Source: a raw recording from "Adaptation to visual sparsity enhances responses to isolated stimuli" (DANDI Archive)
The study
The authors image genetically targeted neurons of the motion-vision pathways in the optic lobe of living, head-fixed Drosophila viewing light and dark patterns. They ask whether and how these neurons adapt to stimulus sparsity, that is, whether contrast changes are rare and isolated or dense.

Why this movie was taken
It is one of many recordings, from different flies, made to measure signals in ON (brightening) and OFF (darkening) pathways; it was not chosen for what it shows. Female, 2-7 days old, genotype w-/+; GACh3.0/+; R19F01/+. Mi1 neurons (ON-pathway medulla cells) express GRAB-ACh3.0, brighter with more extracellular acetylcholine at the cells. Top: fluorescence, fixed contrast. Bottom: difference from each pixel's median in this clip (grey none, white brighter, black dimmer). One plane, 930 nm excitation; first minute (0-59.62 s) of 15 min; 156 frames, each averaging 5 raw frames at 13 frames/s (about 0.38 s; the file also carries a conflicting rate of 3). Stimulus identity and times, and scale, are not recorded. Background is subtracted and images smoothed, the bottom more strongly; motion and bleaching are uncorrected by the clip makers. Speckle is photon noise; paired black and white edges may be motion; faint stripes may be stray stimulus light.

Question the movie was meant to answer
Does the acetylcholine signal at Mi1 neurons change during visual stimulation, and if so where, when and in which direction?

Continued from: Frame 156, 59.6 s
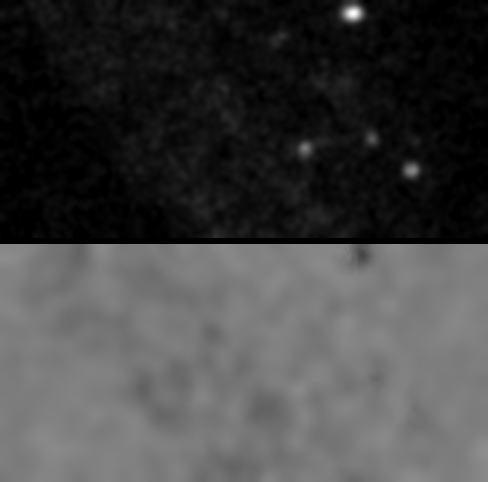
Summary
Mi1 neurons repeat across medulla columns. In known circuitry, brightening silences glutamatergic L1, relieves Mi1 of inhibition and lets it release acetylcholine onto T4 dendrites. GRAB-ACh3.0 on the Mi1 membrane reports acetylcholine outside the cell, from Mi1 or from cholinergic neighbours such as L3 and L5. The arbors start about 40% (upper half) to 70% (lower half) above their one-minute median and fall to near it by about 3.5 s. Seven brief rises then brighten nearly the whole band together at 4.2, 6.2, 8.1, 10.0, 12.3, 14.2 and 16.2 s, on average by about 30% in the lower half and 15% in the upper half. A weak local patch follows at 18.5-20.8 s. Later rises travel along the columns: from upper to lower at 28.1-28.5 s, lower to upper at 37.3-38.1 and 45.8-46.5 s, and upper to lower at 55.8-56.5 s. Between them the signal sags by up to about 20%. Four other flies with this sensor brighten at matching times. Tissue movement alters the pattern, especially near 28.5 and 37.7 s, but does not explain the rhythm.

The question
Yes, most probably: the acetylcholine signal rises during stimulation, first across the whole band about every 2 s and later column by column. The rises are upward and brief, falling to about a third within one 0.38 s frame and nearly gone in two. The compact spots neither brighten nor jump consistently with the 2 s rises, and at 45.8 s the lowest columns brighten while the spots barely move. In a fly with a glutamate sensor on Mi1, glutamate falls near the early rises and peaks about 1 s later, as expected if the rises follow brightening. The stimulus is not recorded, so its identity, probably full-field changes and then moving edges or bars, is inferred. If the file's conflicting frame rate were right, the intervals would be about four times longer. The early fall is common to these flies but could combine an onset response, bleaching and falling acetylcholine.

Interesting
1. The travelling rises reverse direction (down, up, up, down the band), and several flies share that order. Retinotopic release under a moving edge or bar is likely, with moderate to high confidence. Aligning each column's rise time to recorded stimulus position would test it, and would show whether light or dark edges drive it.

2. The sensor returns within one or two frames, faster than the 0.9-3.7 s switch-off reported in slices (PMC9363114). Fast clearance by cholinesterase, with only brief binding, may explain this, with low confidence. Raw frames at full rate, with and without a cholinesterase inhibitor, would measure it.

3. The baseline sags between travelling rises (32-36.5, 42-45 and 48-53 s) and partly recovers, so bleaching is not the only cause. Tonic acetylcholine may fall in a dark or static scene, with low to moderate confidence. An acetylcholine-insensitive sensor and controlled background light would separate this from focus drift.

